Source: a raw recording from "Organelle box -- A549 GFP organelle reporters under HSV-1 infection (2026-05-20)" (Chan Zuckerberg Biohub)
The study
Live A549 human lung adenocarcinoma cells, each well carrying one GFP-tagged organelle marker (eight markers in all), are left uninfected or given mCherry-tagged herpes simplex virus 1 (HSV-1) at MOI 3 and filmed on a spinning-disk confocal. The collection pairs organelle, label-free, virus and DNA images of the same fields.

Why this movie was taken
It is one of 16 fields of infected well B4 with GFP-tagged VPS35 (retromer/endosomes); 9 uninfected fields from well A4 are the control. It was not chosen for what it shows and may be uneventful. Four panels of one field: top left, VPS35 GFP (maximum projection, which may not span the whole cell depth); top right, label-free phase, one plane; bottom left, the virus's mCherry, which fills infected cells, one plane; bottom right, Hoechst (DNA), one plane. Eight frames, at 0, 3, 6, 9, 12, 15, 18 and 21 h after virus was added; 0.349 µm per pixel. Cells can move, divide or detach unseen between frames. Contrast is fixed, with gamma 0.7 for fluorescence; the brightest parts can saturate. Bleaching, drift and focus are uncorrected. Fields of one well may overlap and are not independent replicates.

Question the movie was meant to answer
Over 21 h after virus is added, do the VPS35 signal, cell shape, viral mCherry and nuclear DNA stain change, and if so when and in which cells?

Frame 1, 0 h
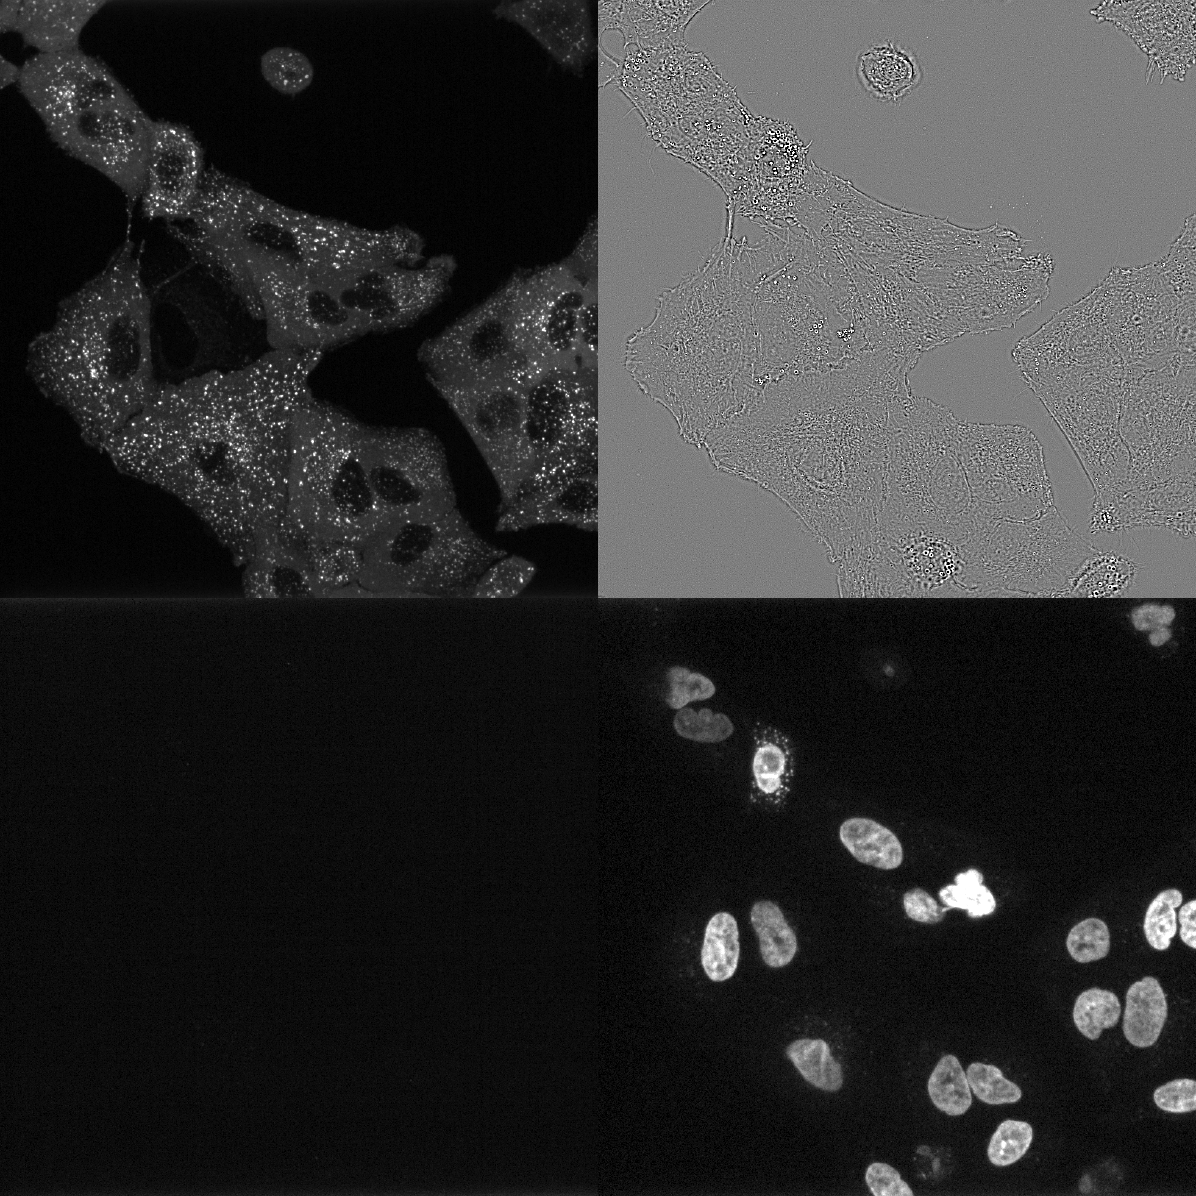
These A549 lung epithelial cells carry GFP on VPS35, the scaffold of retromer, a complex that cycles between cytosol and endosomes. On endosomal membrane it gathers receptors and sends them back to the Golgi or plasma membrane, sparing them from lysosomes. Both pools show here: many bright puncta scattered through the cytoplasm, which are probably retromer-coated endosomes, over a dimmer cytosolic haze that the nuclei exclude. Expression varies, and one spread cell in the left island has almost no GFP although its nucleus looks ordinary.

HSV-1 has just been added. From other work, it delivers its genome to the nucleus, expresses genes in waves, replicates DNA there and later wraps capsids in Golgi- or endosome-derived membrane, so endosomal sorting could be disturbed. The mCherry will report viral gene expression rather than entry.

No cell shows mCherry yet, as expected before viral genes are expressed. Most cells are flat, joined in islands, with oval, textured nuclei, so this is the baseline. A few already differ: one compact cell has a bright, ring-like nucleus and Hoechst-positive specks in its cytoplasm, another nucleus is intensely stained and lobed, and an isolated cell is round. These are too early to blame on infection; they probably reflect stress, death, division or loose attachment.

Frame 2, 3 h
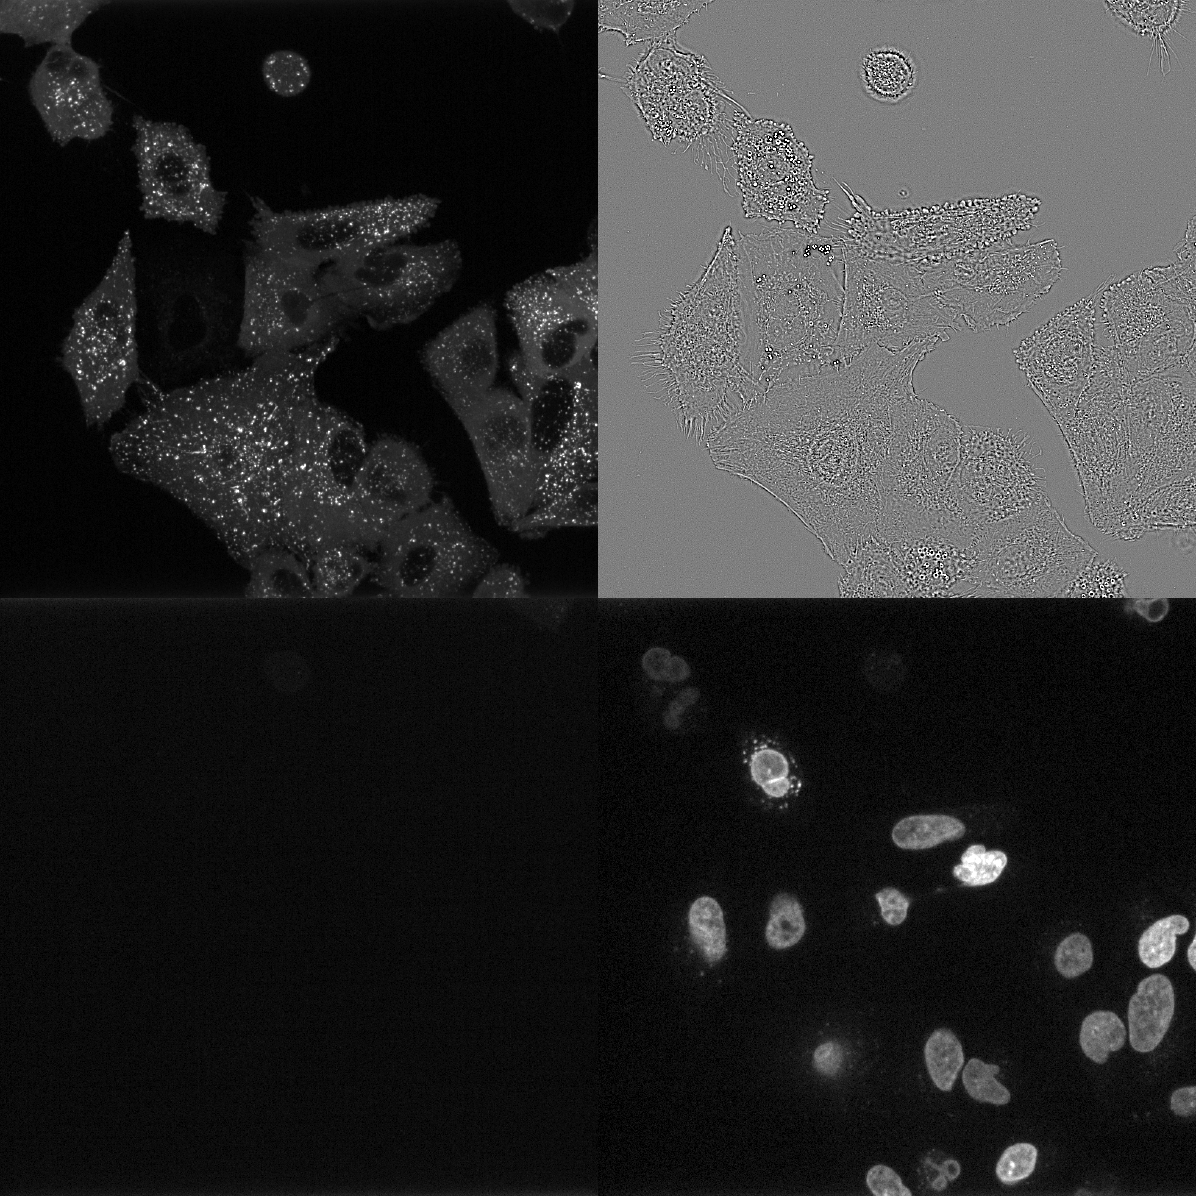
The cells are pulling in their edges and loosening from one another before clear viral mCherry appears. The upper-left chain has broken into separate cells, the left cell has narrowed and trails retraction fibres, and a cell atop the central island is now a slim, thick-edged strip. Contracting actomyosin and weakening adhesions would do this. Ordinary motility is a poor explanation: three uninfected fields spread over the same 3 h while three infected fields, this one included, shrink. An early effect of the virus or its inoculum is therefore likely, although handling differences between two single wells cannot be excluded.

The isolated round cell and one at the upper-right edge show barely detectable mCherry, probably the start of viral expression, since no uninfected cell rises above background. VPS35 puncta persist at almost the same density, so retromer remains on endosomes.

Most nuclei remain textured, while the upper-right one is now ring-like. The cell with Hoechst specks remains attached, and the lobed nucleus is still joined to its small neighbour by a faint thread, probably a chromatin bridge from faulty division, making death less likely there.

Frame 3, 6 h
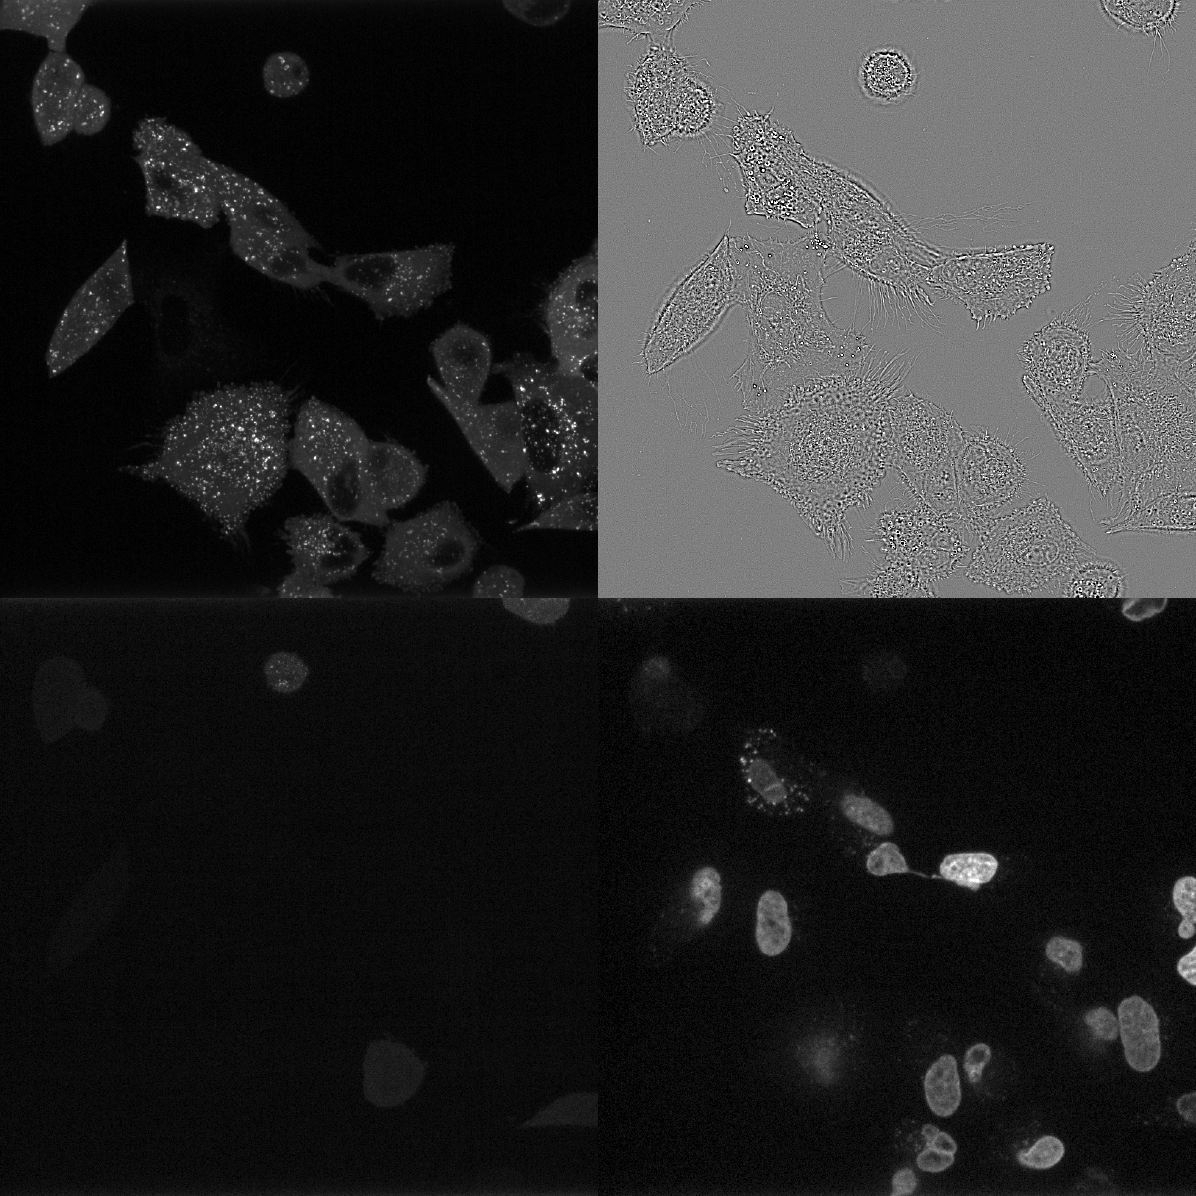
Viral gene expression is now under way in a minority of cells. The round cell and the upper-right edge cell, only suspect at 3 h, have clearer mCherry, and it is newly visible in a rounded cell of the lower island, a wedge-shaped cell at the right edge and, more faintly, the upper-left pair and the narrow left cell. Such staggering probably reflects how many genomes each nucleus received and when.

In the lower-island cell the nucleus has become small and ring-like, and the upper-right nucleus remains rim-stained. This fits viral replication compartments pushing chromatin outward, though a single plane through a rounding cell could look similar.

Contraction has spread further: the large cell has pulled inward on retraction fibres, opening gaps in its island, yet it lacks detectable mCherry. Uninfected fields keep spreading over these hours, so this retraction probably belongs to the infected well and precedes the reporter in such cells; contact with virus, early infection or signals from neighbours could each cause it. VPS35 puncta persist, so retromer has not obviously left endosomes. The chromatin bridge is now plain, supporting faulty division.

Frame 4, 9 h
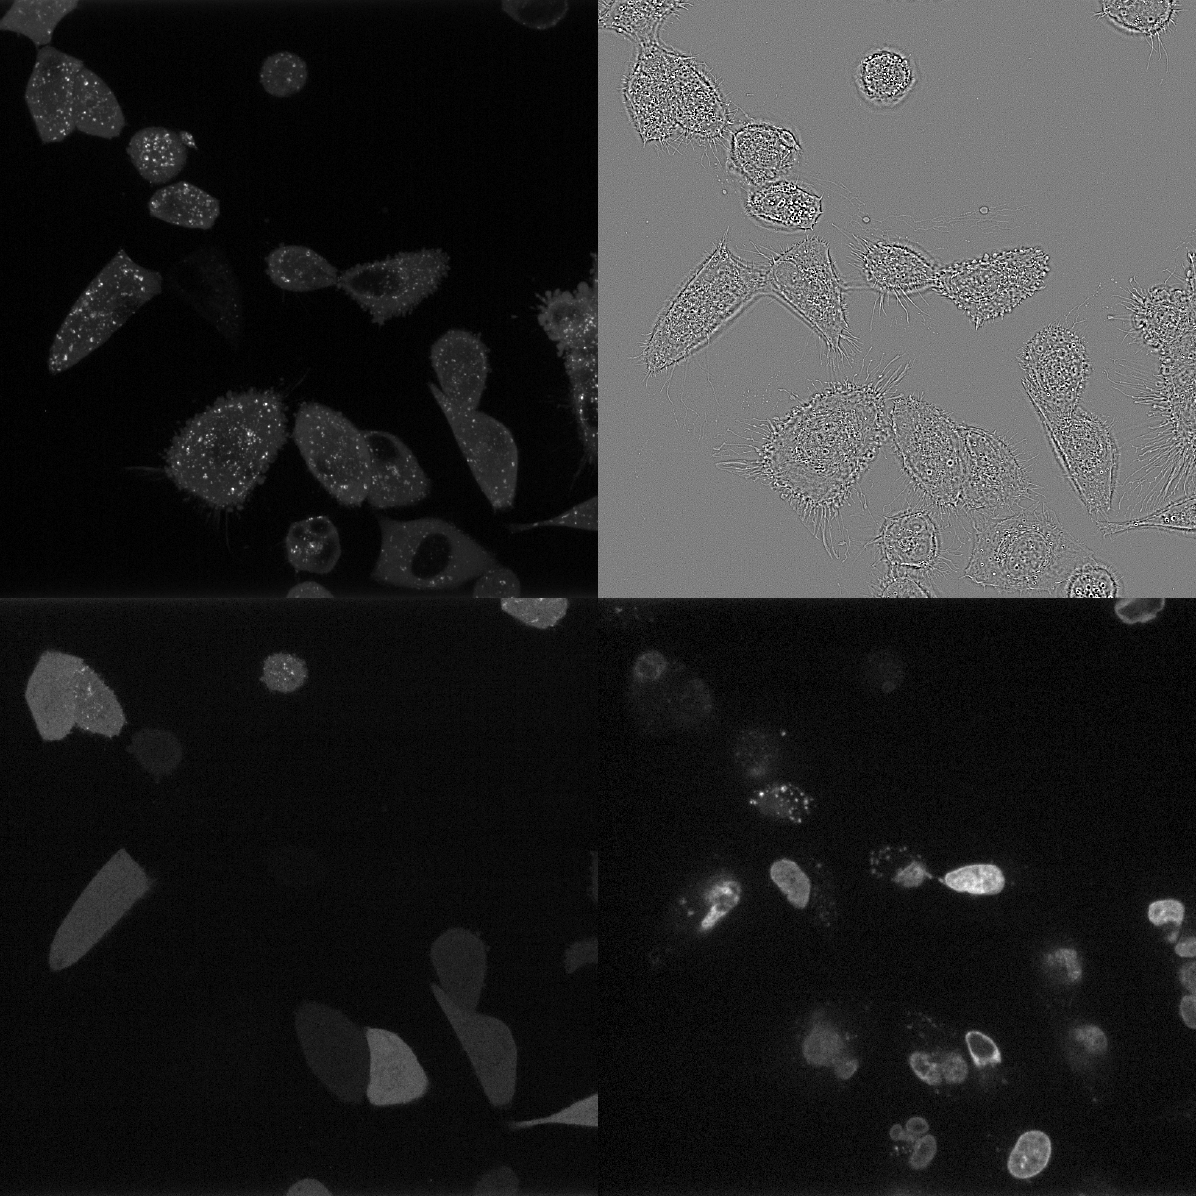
Viral expression has moved from onset to rapid accumulation. mCherry rises strongly in the upper-left pair, the narrow left cell and the lower-island cell, and newly appears in the right-hand pair, some right-edge cells and, faintly, the lower-island cell's neighbour, an upper compact cell and the smaller bridged cell. The round cell's signal about doubles, and uninfected cells show none, so it too is probably expressing viral genes despite its granular look.

The brightest lower-island cell now has a hollow nucleus with a sharp Hoechst rim, strengthening the case for replication compartments displacing chromatin. Its neighbour's nucleus, a single oval at 6 h, is now two-lobed. The narrow left cell's chromatin is clumped around dark spaces, probably the same process.

Contraction now affects most cells. The upper chain has split, leaving two compact cells beside the still-bridged pair, and the right-hand island has withdrawn. The large cell and the low-GFP cell shrink without detectable mCherry, so rounding still does not track the reporter.

VPS35 puncta persist in the strongly positive left cells. They are sparse in the right-hand pair, but were so before its mCherry appeared, and sparse in an mCherry-negative lower cell, so punctum number does not simply follow reporter level.

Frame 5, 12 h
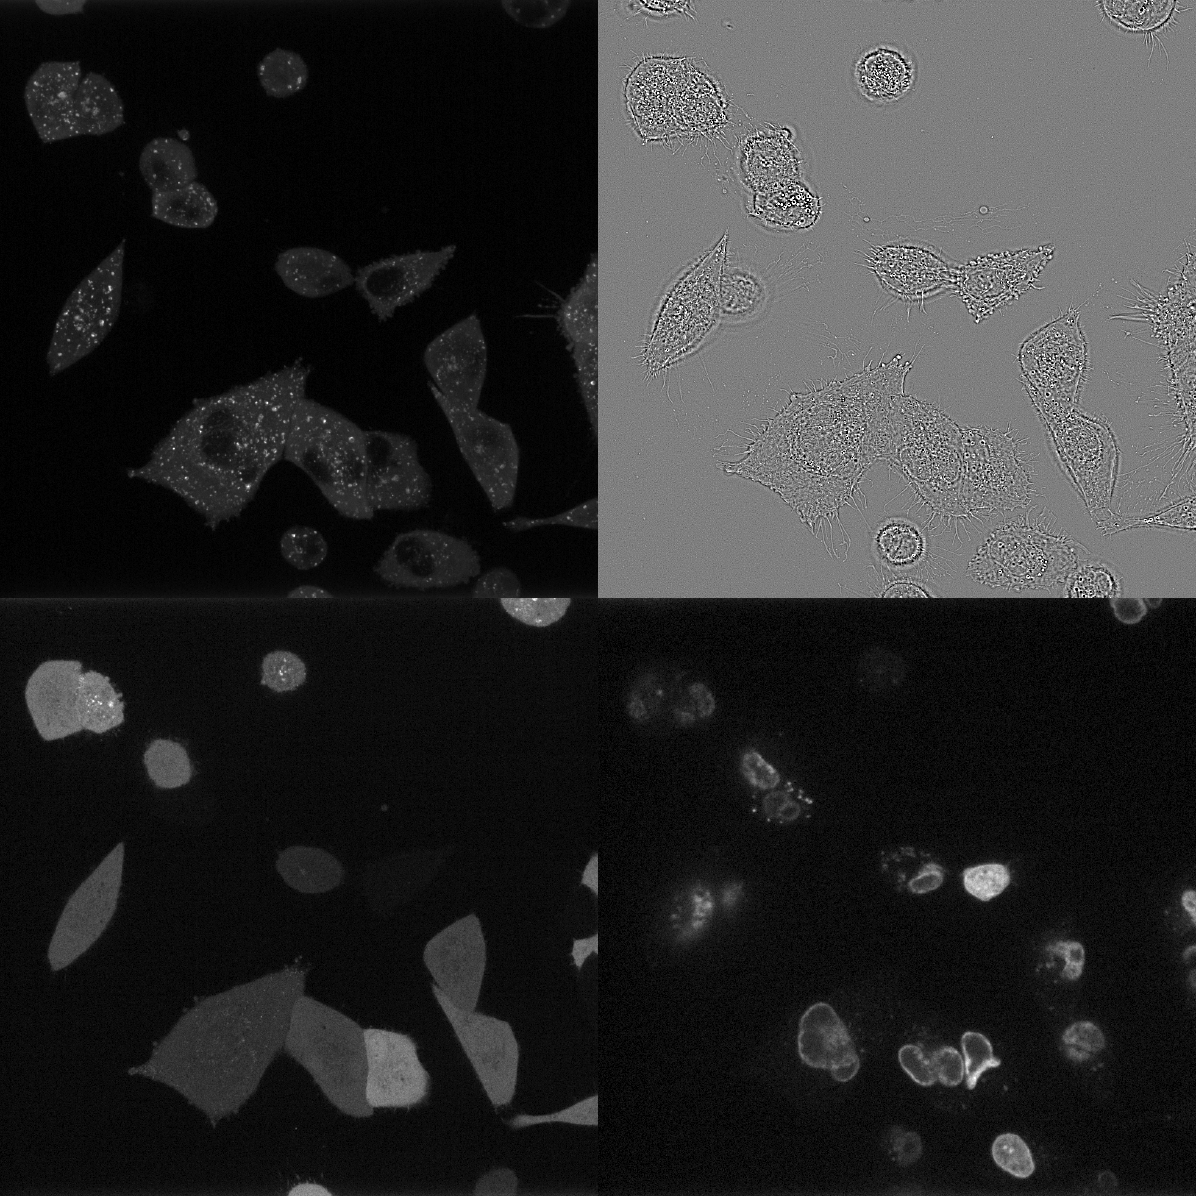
Viral expression has now reached cells that were negative or only suspect. The large cell, dark at 9 h, fills with mCherry. The smaller bridged cell is now clearly positive and its partner just detectable, while the upper compact cell brightens strongly. These could be slow primary infections or spread from neighbours; 3 h sampling cannot separate them.

Nuclear remodelling accompanies this rise. The large cell's nucleus and its neighbour's two lobes now have dim interiors and sharp Hoechst rims, and the smaller bridged nucleus is ring-like, as expected if replication compartments push chromatin outward. The barely positive partner stays textured.

The large cell has re-spread against its neighbour while turning positive, so its earlier retraction was reversible and not a one-way viral rounding. Conversely, the low-GFP cell has rounded without detectable mCherry.

VPS35 puncta thin out in the upper compact cell but stay abundant in the large and narrow left cells, so retromer's response still varies between cells.

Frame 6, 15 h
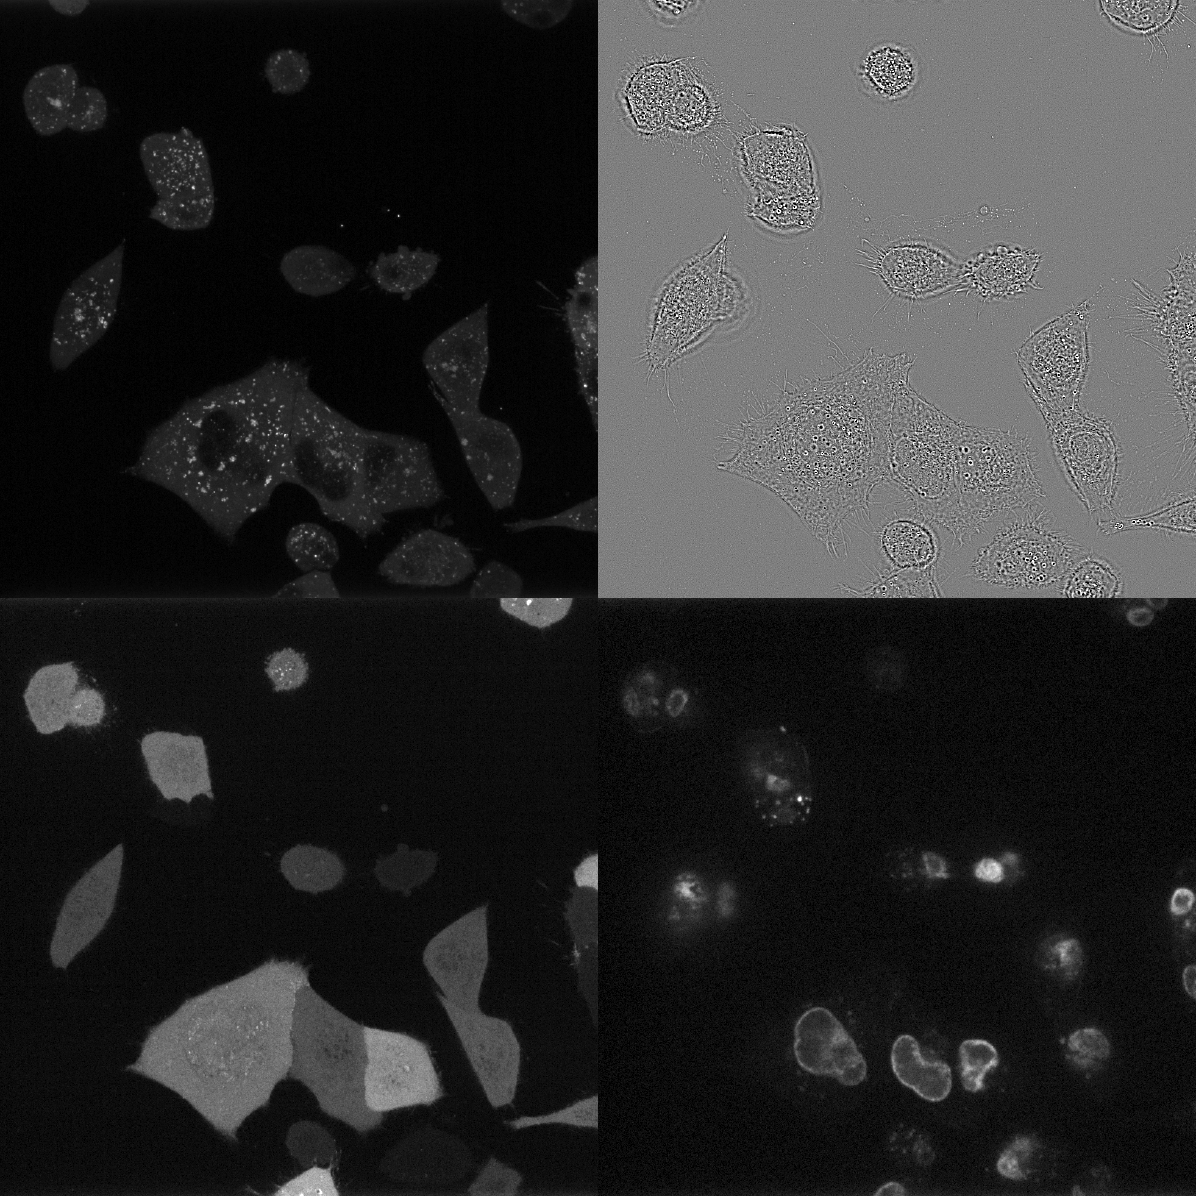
Viral expression is accelerating in late-starting cells. mCherry in the large cell rises about 3.5-fold and overtakes its previously brighter neighbour, so onset time alone does not set reporter level. The lower round cell, the flatter cell beside it and the right-edge cell become faintly positive, from either slow primary infection or spread. Sharp mCherry steps at cell borders argue against fusion, including in the upper compact pair, where the partner stays nearly dark.

Chromatin remains rim-like in the lower island. In the faintly positive flatter cell the nucleus looks patchy but blurred, so early clumping and a shift out of the plane cannot be told apart. The bridged partner has contracted and blebbed around a small, bright nucleus, suggesting stress or early death.

VPS35 puncta return in the upper compact cell, so their thinning at 12 h was not lasting retromer loss. They are conspicuous in the large cell, while in the upper-left pair they are fewer, with one bright cluster, perhaps gathered endosomes as those cells round.

